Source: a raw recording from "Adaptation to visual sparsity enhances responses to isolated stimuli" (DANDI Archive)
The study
The authors image genetically targeted neurons of the motion-vision pathways in the optic lobe of living, head-fixed Drosophila by two-photon microscopy while the fly views light and dark patterns. They ask whether and how responses depend on stimulus sparsity, that is, whether contrast changes are rare and isolated or dense.

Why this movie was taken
It is one recording of many, across ON- and OFF-pathway cell types, and was not chosen for what it shows. Here Tm1 neurons (OFF-pathway medulla cells) express GCaMP6f (brighter = more calcium) in a female, 2-7 days old (w+; R41G07AD, UAS-GC6f; R74G01DBD/+). Top: fluorescence, fixed contrast. Bottom: difference from each pixel's median in this clip (grey none, white brighter, black dimmer). One optical plane; first minute of a 15 min recording; 195 frames, 0-59.69 s, each averaging 4 raw frames at a stated 13 frames/s (the file also carries a conflicting rate of 3). Background subtracted and smoothed; motion and bleaching not further corrected, so whole-image jumps and paired black and white edges may be movement, faint stripes stray stimulus light, and speckle photon noise. Stimulus identity and times, scale and orientation are not recorded.

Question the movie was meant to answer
Does calcium in Tm1 neurons change during visual stimulation, and if so where, when and in which direction?

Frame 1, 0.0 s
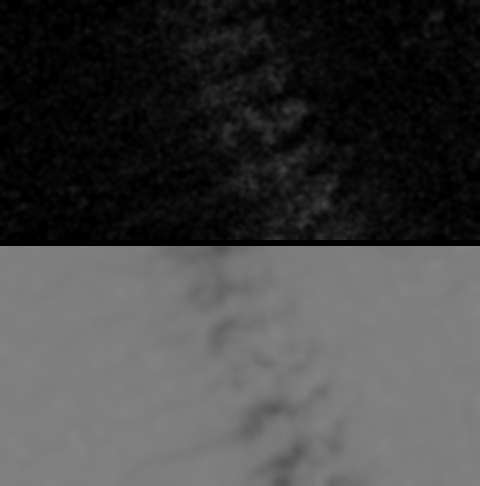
Tm1 neurons carry the OFF signal through the fly's motion pathway. From other work, each visual column has one Tm1 cell, driven mainly by the lamina neuron L2, with arbors in several medulla layers and an axon ending in the first layer of the lobula. There its cholinergic terminal contacts T5, the first direction-selective cells for moving dark edges. Tm1 depolarises when its small patch of visual space darkens, calcium enters, and GCaMP6f brightens over tenths of a second. The recording asks whether this happens when contrast changes, and whether rare and dense changes act differently.

At the outset, the labelled processes form a dim, patchy, oblique band, probably one layer of arbors or terminals from neighbouring columns; the plane alone does not say whether it lies in medulla or lobula. Several patches along the band, and a thin process running into it, sit below their own median for this minute, while others are near it. Calcium in those patches is therefore probably low, as in cells not currently driven by darkening. Few bright partners accompany the dark patches, which argues against a simple sideways shift, though a small change of focus could also dim them. A single frame cannot tie this state to a stimulus.

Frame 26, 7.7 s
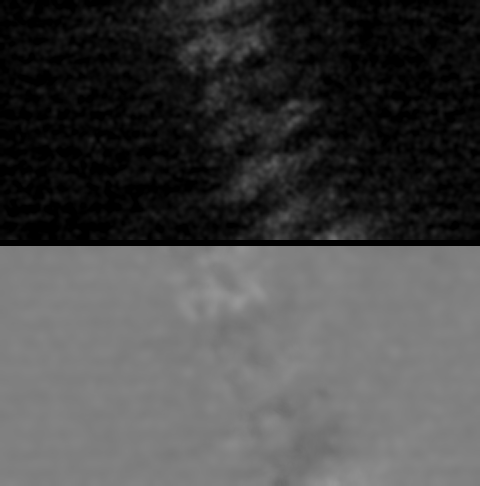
Tm1 cells now show calcium rises that come and go in different arbors at different times, as expected if each cell reports its own patch of visual space, with one brief shared rise among them. At 0.6-0.9 s arbors just above the middle of the band brighten, and from 0.9 s a partly imaged arbor at the lower end rises and stays high for about 3 s. By 2.2-2.5 s an elongated lower-middle arbor stands out from its near neighbours, then fades. At 4.3 s most arbors dim; at 4.6 s those from upper-middle to lowest are all raised, and by 5.2 s most are back near rest. At 6.5-7.7 s modest activity sits in the arbors at the opposite, upper end.

A shift or focus change would not pick out single arbors this way, so these are probably calcium responses to local darkening, and the 4.6 s rise perhaps to a broader one. The processes seem to join arbors from one side only, which favours axon terminals, probably in the lobula. Speckle and faint stripes grow after about 4 s, suggesting stronger stimulus light, but its contrast is unknown; the softer arbors at 7.7 s may partly reflect movement.

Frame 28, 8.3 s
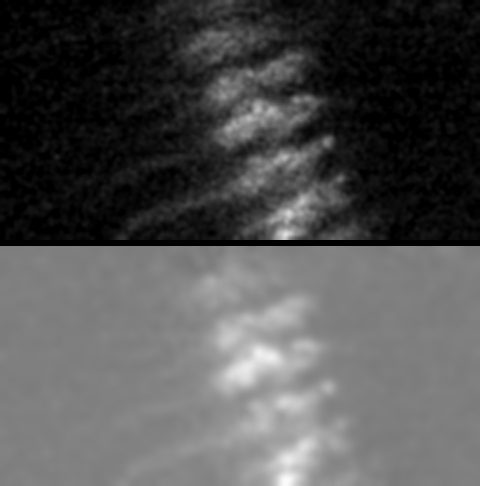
Tm1 cells in most of the imaged columns now raise calcium almost together, more strongly than in the brief shared rise at 4.6 s and unlike the scattered single-arbor responses. At 8.0 s only the arbors toward the upper end of the band are modestly above their median, while those at the lower end are still at or below theirs. By 8.3 s, one frame later, four or five neighbouring arbors are bright along their length, strongest in the middle and at the lower end, and the uppermost has eased slightly. The thin processes feeding them brighten too, so the rise probably includes axons as well as arbors.

A broad darkening across several columns would explain this, with L2 depolarising neighbouring Tm1 cells together. The upper-to-lower order could reflect a moving dark edge, but 0.3 s sampling cannot establish that. The gain has almost no dark partners, arguing against sideways movement alone. The arbors look smeared rather than sharper, so refocusing is unlikely to create the rise, though movement or a different depth may shape it.

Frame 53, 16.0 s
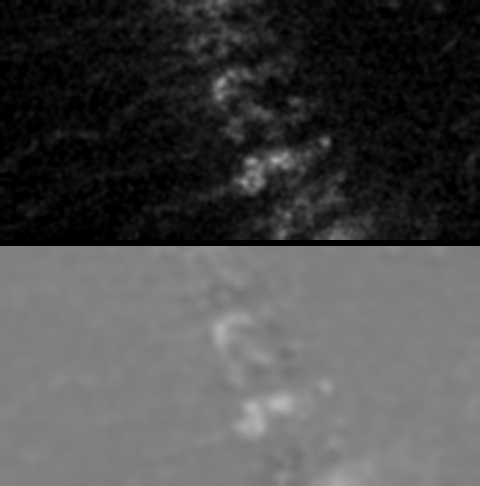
The Tm1 cells complete their shared rise from upper to lower columns, go back to responding singly, then show a weaker sequence in the opposite direction. At 8.6 s the two lower arbors are still strongly raised while the uppermost has recovered, and by 8.9 s nearly all are close to rest. The lower-middle arbor rises again by 9.5 s and stays bright with its incoming process through 11.7 s, while the lowest starts below its median. At 12.6 s the lowest arbor brightens briefly; at 12.9 s it has fallen back and the middle and upper-middle arbors are strongly raised. By 14.8 s the lower-middle arbor is bright again, and at 16.0 s it is still raised, as is one end of the upper-middle arbor.

These differences in timing between neighbours probably reflect separate visual inputs: a column that darkens drives its own Tm1 cell, and calcium is then cleared as the drive ends. The lower-to-upper order at 12.6-12.9 s would fit a dark edge crossing the columns the other way, or separate darkenings. The general dimming at 13.5 s is less certain, since the arbors also blur. Paired edges at 9.5 s indicate movement too.

The arbors now resolve into clustered swellings, probably synaptic boutons.

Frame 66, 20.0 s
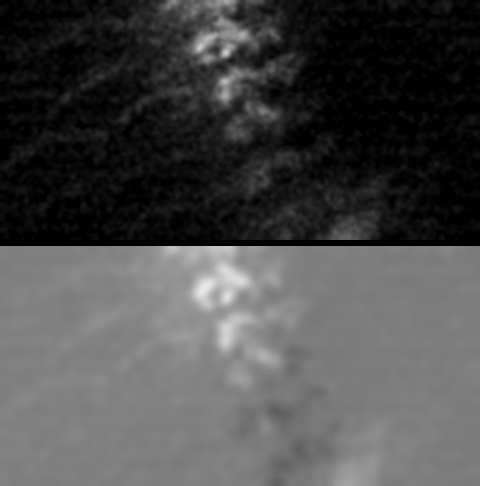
Calcium in the Tm1 cells shifts from the lower columns to the upper ones, while neighbouring cells keep their own timing. The lower arbor that was raised at 16.0 s nearly returns to its median by 17.8 s, is bright again at 18.8 s, and falls slightly below it by 20.0 s. Meanwhile an arbor higher in the band stays raised from 16.6 to 18.8 s, so the lower arbor's dip is not general dimming. A partly imaged arbor at the lowest edge reaches a plateau by 17.2 s, holds it to 19.7 s and then loses most of it within one frame. GCaMP6f usually decays within a second, so this plateau suggests lasting or repeated darkening.

After a general dip at 19.7 s, the uppermost arbors and their incoming axons brighten sharply at 20.0 s. This is probably a new OFF response shared by adjacent columns. The lower arbors also blur then, so a tilt or depth change may exaggerate the contrast; low calcium there need not mean active inhibition.

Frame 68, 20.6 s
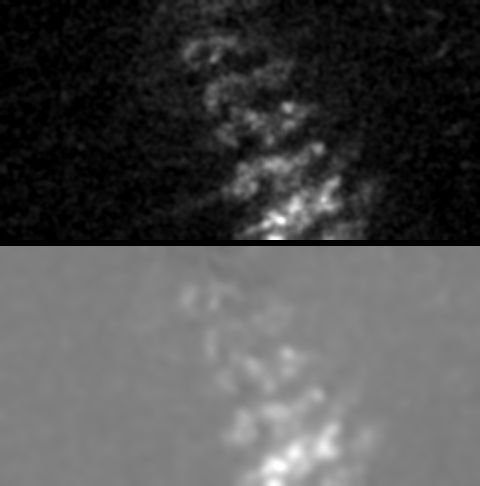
Calcium rises in the lower Tm1 cells just as it falls in the upper ones, so activity passes down the row of columns within about 0.6 s. At 20.3 s the middle and lower arbors, at or below their medians one frame before, are strongly raised along with an incoming axon, while the uppermost have begun to dim. By 20.6 s the upper and middle arbors have fallen further, and only the lowest stays strongly raised.

Refocusing may have sharpened the lower arbors, but would not by itself lift them so far above their medians. The arbors still look crisp as the middle ones fade, so that fall is probably calcium clearance. The axon fades almost completely, perhaps because thin processes clear calcium quickly, though it may have left the plane.

The upper-to-lower order resembles that at 8.0-8.3 s and fits a dark edge crossing neighbouring receptive fields; successive separate darkenings would also fit.

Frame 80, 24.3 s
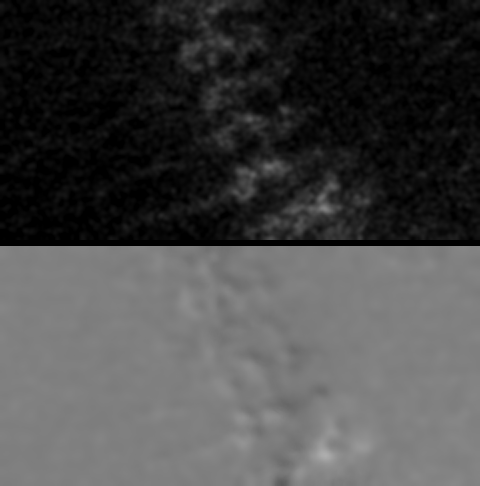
The Tm1 cells end their strong response quickly, and after a faint rise higher up one lower-middle cell responds largely on its own. The lowest arbor falls from far above its median at 20.6 s to slightly below it at 21.2 s. This fits calcium clearance and fast GCaMP6f decay once the OFF drive stops, although blurring there may exaggerate the drop. At 21.2-21.5 s the upper-middle and middle arbors are modestly and briefly raised.

The arbor just above the lowest climbs from 21.5 s and stays high through 23.1 s, with its incoming axon clearest at 23.1 s, then fades by 24.3 s. The axon's return with its own arbor supports a real calcium rise along that cell. Such a slow rise and hold suggests sustained or repeated darkening of its column.

Two boutons in the next arbor up also brighten at 22.5-23.1 s while the rest of it dims, so what I called one arbor may contain terminals of more than one cell.

At 24.3 s most arbors are near baseline; paired light and dark edges there indicate movement, leaving the lowest arbor's slight rise uncertain.

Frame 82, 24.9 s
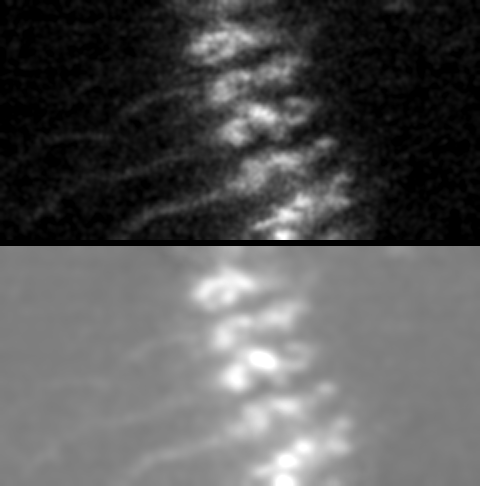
The Tm1 cells again respond across the whole row, but now calcium rises first in the lower columns and then in the upper ones, the reverse of the order at 20.0-20.6 s. By 24.6 s the lowest arbor and its neighbour above are far above their medians, the middle arbor is modestly raised, and the uppermost are at or slightly below theirs. By 24.9 s the middle and upper arbors are strongly raised, while the lower ones have dimmed but remain elevated.

This reversal argues against a fixed difference in response delay between cells. It fits a dark edge crossing the receptive fields the other way, or separate local darkenings. From other work, Tm1 is not direction-selective, so either order could arise here, with T5 extracting direction downstream.

Several incoming axons are also visible at 24.9 s, supporting responses in several cells. One brightens while its own arbor fades, so a small movement into the plane may contribute, as slight shifts and blurring of the lower arbors also suggest.

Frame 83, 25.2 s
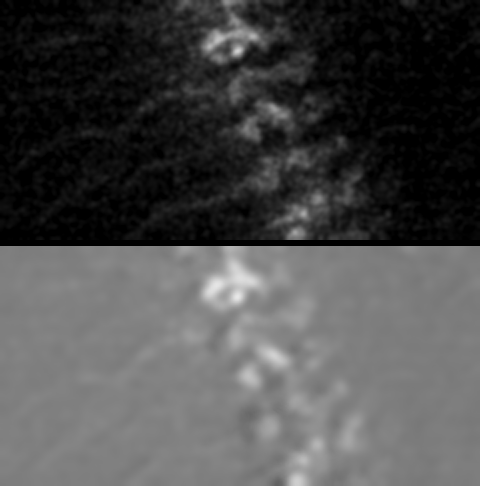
The shared calcium rise in the Tm1 cells ends within one 0.3 s frame in all but the uppermost column. The uppermost arbor stays far above its median, with one bouton as bright as or brighter than before. The arbors below it keep only part of their rise, and the lower axons fade almost to their medians. The cell at the upper end is thus the last to stay strongly active, extending the lower-to-upper order of 24.6-24.9 s. This again fits a dark edge reaching its column last, though a longer darkening there would also fit.

The fall is probably rapid calcium clearance and GCaMP6f decay after the OFF drive stops. However, the whole row has also shifted sideways by roughly the same amount, leaving a dark margin beside the lower-middle arbor. The terminals keep recognisable shapes, so sideways movement alone does not explain their dimming, but an accompanying depth change could exaggerate it, especially in the thin axons.

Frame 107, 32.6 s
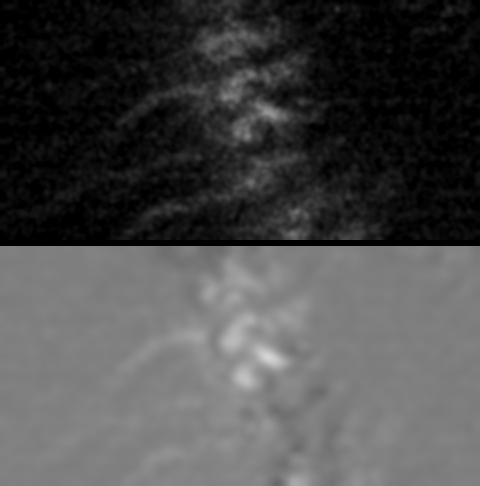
The Tm1 cells return to a shared low state, then the lower columns mount a strong response lasting about 3 s. By 26.5 s even the uppermost arbor is back near its median, so its late activity was temporary. After a slight rise in the upper arbors at 27.4-27.7 s, the lower-middle cell rises at 28.3 s and is strongly raised at 28.9 s, from its incoming axon through its boutons to a bright swelling at the far tip. This supports an axon terminal filled with calcium along its length.

By 30.2 s the lowest arbors are brighter still; at 31.4 s they stay high while the lower-middle cell has nearly recovered. Activity thus moves down the row over seconds, slower than the earlier sweeps, probably reflecting successive or lasting darkening.

After a blurred, general dip at 32.3 s, the upper-middle and middle terminals rise with an axon at 32.6 s while the lowest remain at or below their medians. Blurring and dark margins indicate movement, so the lower drop may be exaggerated, but the shift in activity is probably real.

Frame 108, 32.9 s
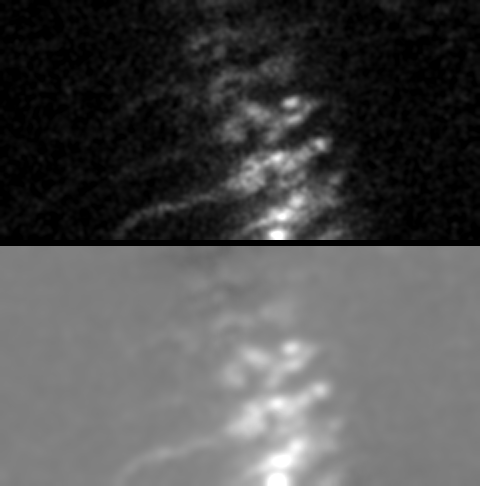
The Tm1 cells in the middle and lower columns now carry high calcium together, while the upper ones fall back toward their medians. Within one 0.3 s frame the lowest terminals go from mixed, near-median signal to among the strongest yet. The lower-middle cell fills from its incoming axon, already faintly raised, through its boutons to the swelling at its far tip. The middle terminal stays raised and gains bright distal boutons, while the uppermost terminals and the upper axon fade.

This fits a new OFF drive to the lower columns, perhaps a dark edge moving down the row as suggested at 20.0-20.6 s. However, the terminals also snap from blurred to crisp, as they did then, so part of this apparent sweep may be a recurring tilt or depth change. Refocusing alone should not lift them this far above their medians, so calcium is probably high. The quick recovery makes the lower cells' drop at 32.6 s less secure: they may partly have left the plane.

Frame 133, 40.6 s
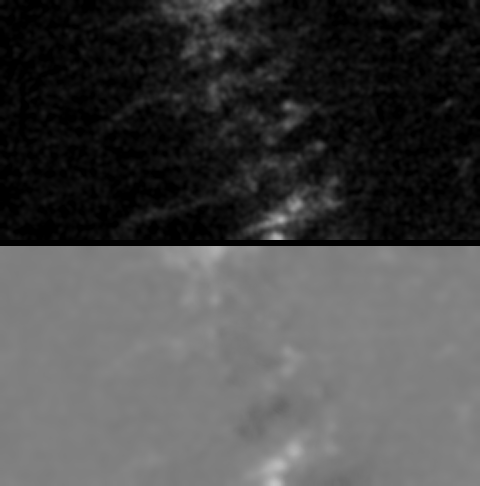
The Tm1 cells let their shared calcium rise subside, then resume weaker, separate responses around a quiet spell. By 34.2 s the middle terminal is back near its median and the lower-middle one keeps only a slight rise, while the lowest is raised through 36.6 s, so its OFF drive probably lasts longer or repeats. After a general dip, two distal boutons of the middle terminal brighten sharply at 37.2 s, and the upper-middle terminal follows at 37.5 s. By 38.2 s the lower terminals are below their medians, though blurring deepens this drop.

The same distal boutons and the upper-middle terminal rise again at 39.4-40.3 s. Both times the middle terminal's proximal boutons stay near median. This strengthens the idea that the middle arbor includes more than one cell, though local calcium entry is possible. The lowest terminal peaks near 40.0 s and is still raised at 40.6 s, when a partly imaged terminal at the upper edge rises.

The lower-middle terminal is now below its median beside a bright neighbour, so general dimming cannot explain it. Because the median includes active periods, this may simply be resting calcium. In another study Tm1 terminals did not respond to bright bars (PMC8371135), so inhibition by local brightening has little support here.

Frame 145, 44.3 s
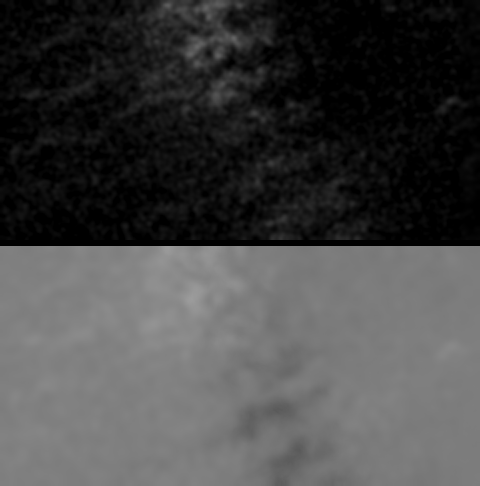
The Tm1 cells continue to respond singly: the lowest terminal ends its response, then the lower-middle cell shows a brief one of its own. The lowest terminal stays raised to 41.2 s and falls over roughly the next second, probably as its OFF drive ends. The uppermost, partly imaged terminal stays raised through 42.5 s before easing, so it probably receives separate or longer drive.

The lower-middle terminal, below its median until 41.8 s, brightens by 43.1 s in its distal boutons and far-tip swelling, along with an incoming axon, while its proximal boutons stay below their median. It has largely faded by 43.7 s. Its earlier low signal therefore looks like rest in a responsive terminal. Sideways movement adds a dark margin, but would not make the tip this bright; the split between distal and proximal boutons suggests that this arbor too may hold parts of more than one cell.

At 44.3 s the lower terminals dim and smear while a diffuse glow spreads across the upper terminals and the axon side. Because that glow does not follow single cells, movement or a depth change probably explains much of it; a shared upper response is unproven.

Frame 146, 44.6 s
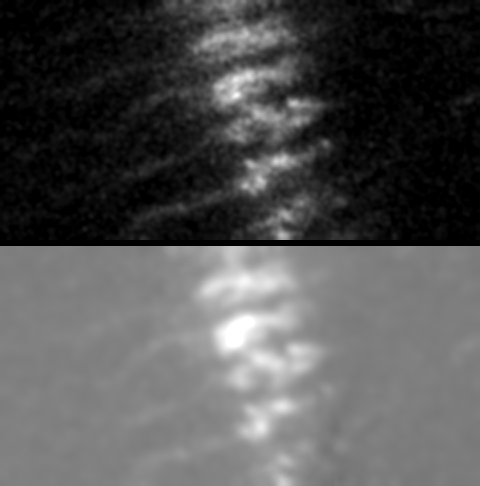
The Tm1 cells now raise calcium together along the whole imaged row, within one 0.3 s frame. The upper-middle terminal is strongest and the lowest weakest, while the lower-middle cell goes from below its median to well above it. Three incoming axons appear, each leading toward its own terminal, so several cells are probably filling with calcium at once. A broad darkening, or a dark edge crossing the columns too fast to resolve, would explain this.

The terminals also go from smeared and barely visible to clearly outlined, though still streaked. A depth change may therefore add to the jump, but there is little matching dimming and most terminals rise far above their medians. The upper glow I doubted at 44.3 s may have included the start of this response.

Shared rises near 8, 20, 33 and 45 s are about 12 s apart. So are the lower-first sequences at 12.6-12.9 and 24.6-25.2 s and the weak middle-to-upper rise at 37.2-37.5 s. This hints at a repeating stimulus that excites the row twice per cycle, though periodic movement could contribute.

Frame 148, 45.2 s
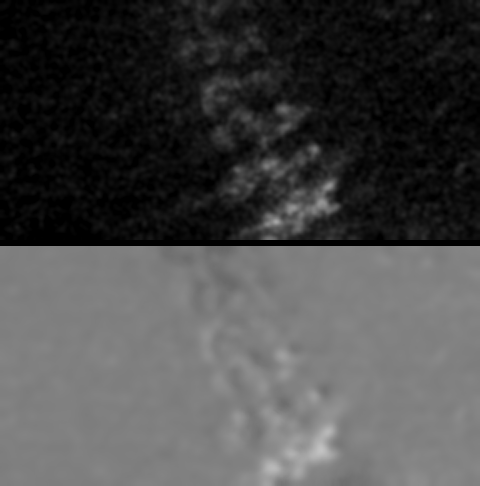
The Tm1 cells pass peak calcium from the upper columns to the lowest, then most return toward rest within 0.6 s. By 44.9 s the upper and upper-middle terminals have lost most of their rise while staying crisp, so this is probably calcium clearance rather than defocus. The lowest terminal, weakest at 44.6 s, is now by far the strongest, and the lower-middle cell keeps its rise, with a brighter far tip. What I called a shared rise at 44.6 s was therefore probably one moment of a rapid upper-to-lower sequence.

By 45.2 s only the lowest terminal stays clearly raised, though it too is falling, and the incoming axons have nearly vanished. The row has shifted sideways, so the fine light and dark edges higher up are movement.

The same order near 8, 20, 33 and 45 s strengthens the case for a repeating stimulus, perhaps a dark edge crossing these receptive fields, although recurring tilt or depth changes may still shape it.

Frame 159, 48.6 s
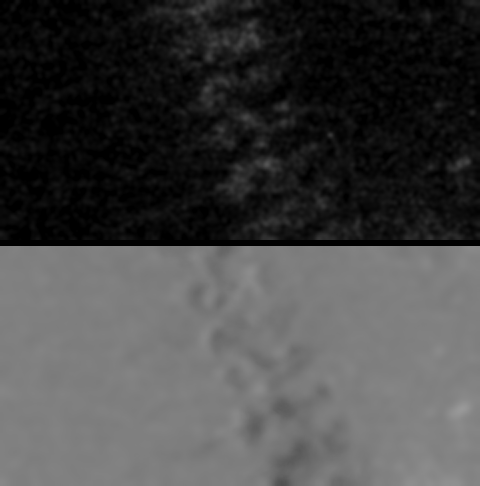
The Tm1 cells settle into a low-calcium state, interrupted mainly by the lower-middle cell. By 45.8 s the lowest terminal has gone from strongly raised to slightly below its median, so its share of the sweep ends within about 0.6 s; general dimming and blur then suggest that a depth change deepens the fall.

The lower-middle terminal brightens modestly by 46.8 s as its incoming axon becomes visible, while the lowest stays low. It is below its median by 47.4 s and only back near it at 48.0 s, with the axon again faintly visible. This fits one brief local OFF drive; a second is uncertain. The proximal boutons carry the signal and the far tip does not, unlike earlier responses; these parts may belong to different cells, or the tip may lie partly out of plane.

At 48.6 s most terminals are at or below their medians. The row has also shifted toward its axon side, so the dark patches beside the boutons partly reflect movement and do not demonstrate inhibition.

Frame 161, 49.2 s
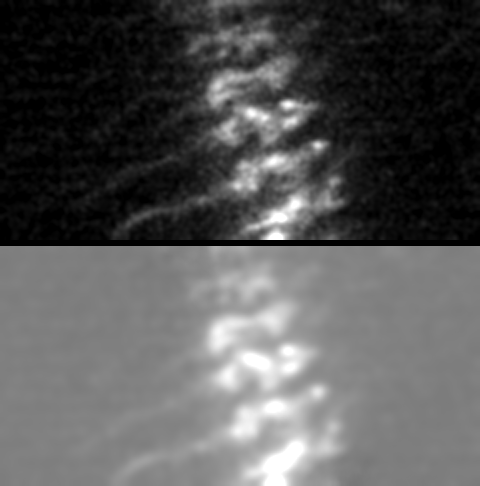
The Tm1 cells leave their low state in a rapid lower-to-upper sequence. At 48.9 s the lowest terminals are already strongly raised and the lower-middle one is rising, while the upper ones remain at or below their medians. By 49.2 s the middle and upper-middle terminals are strongly raised too and the uppermost modestly, with the lowest still high. Refocusing may add to the first jump, but the staggered order suggests calcium entry column by column, as when a dark edge crosses their receptive fields.

The middle terminal's distal boutons lead its proximal ones, again suggesting more than one cell. The lower-middle axon becomes clear only after its terminal brightens, perhaps because calcium builds more slowly there, though it may have entered the plane.

This order closely matches 24.6-24.9 s, about 24.3 s earlier; the opposite sequences at 20.3 and 44.6 s share that interval. The rhythm of about 12 s is therefore probably part of a longer stimulus that repeats every 24.3 s, though synchronised movement remains possible.

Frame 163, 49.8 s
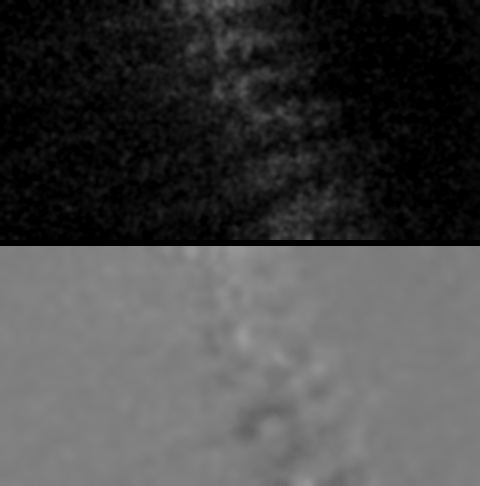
The Tm1 cells complete the lower-to-upper sequence as calcium reaches the uppermost terminals last, then the whole row drops back towards rest. By 49.5 s the uppermost terminals have risen from modest to strong, and upper incoming axons have become visible. The middle and lower terminals have lost much of their rise and the lower-middle axon has dimmed, so these cells are probably clearing calcium while the upper ones are still filling. Opposite changes in crisp neighbours argue against uniform defocus and fit a dark edge reaching the upper columns last.

This repeats the late upper response at 25.2 s, again about 24.3 s apart, strengthening the case for a repeating stimulus. The sideways shift and dark margin beside the lower-middle terminal recur too, so the fly may move in time with the stimulus.

By 49.8 s nearly every terminal is close to its median and the axons have vanished. GCaMP6f decay could account for part of this, but the terminals also smear, so a depth change probably exaggerates the collapse.

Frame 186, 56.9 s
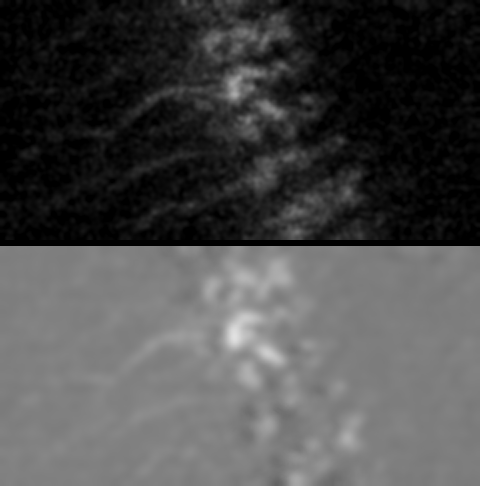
The Tm1 cells rest for several seconds, then activity returns in the lower columns and moves to the upper ones. From 51.1 to 53.5 s most terminals are at or below their medians even when individually resolved, so calcium is probably low rather than hidden by defocus. The lower tips begin to recover at 54.5 s, and by 55.7 s the lowest and lower-middle terminals are raised, with the middle terminal's distal boutons but little of its proximal ones.

After a general dip at 56.6 s, the upper-middle terminal and its axon are well above median at 56.9 s and the uppermost is raised, while the lower ones have faded. The lower terminals have softened and shifted, so movement may exaggerate their loss, but not the upper rise.

This upper pattern matches 32.6 s, 24.3 s earlier, making that shift more credible, and resembles 44.6 s. However, the strong lower-cell activity that began at 28.3 s has only a weaker counterpart here, starting about 2 s later in the repeat. The repeat therefore covers the sweeps better than the single-cell responses, which may reflect varying local input or changes in responsiveness.

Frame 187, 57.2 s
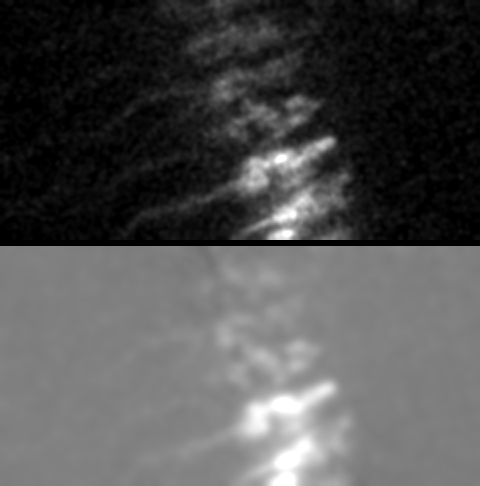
The Tm1 cells pass high calcium from the upper columns to the lower ones within one 0.3 s frame. The lower-middle terminal goes from a faint glow to one of its strongest responses, filled from its incoming axon through its boutons to the far tip. The two lowest terminals rise as sharply, one with its axon now visible. The upper-middle terminal loses about half the rise in its proximal boutons and its axon most of its own, while the middle terminal gains mainly in its distal boutons.

This repeats 32.6-32.9 s, again 24.3 s earlier and with the same order, as expected if a dark edge recrosses these receptive fields and L2 drives each column in turn. The row also shifts toward its axons, as it did then, so recurring movement may exaggerate the jump; the terminals are still streaked, so sharper focus alone is unlikely to cause it. The gain has almost no dark partners and far exceeds what these terminals show when crisp at rest.

In the lowest arbor, the proximal boutons brighten more than twice as strongly as the distal ones, perhaps because they belong to different cells.

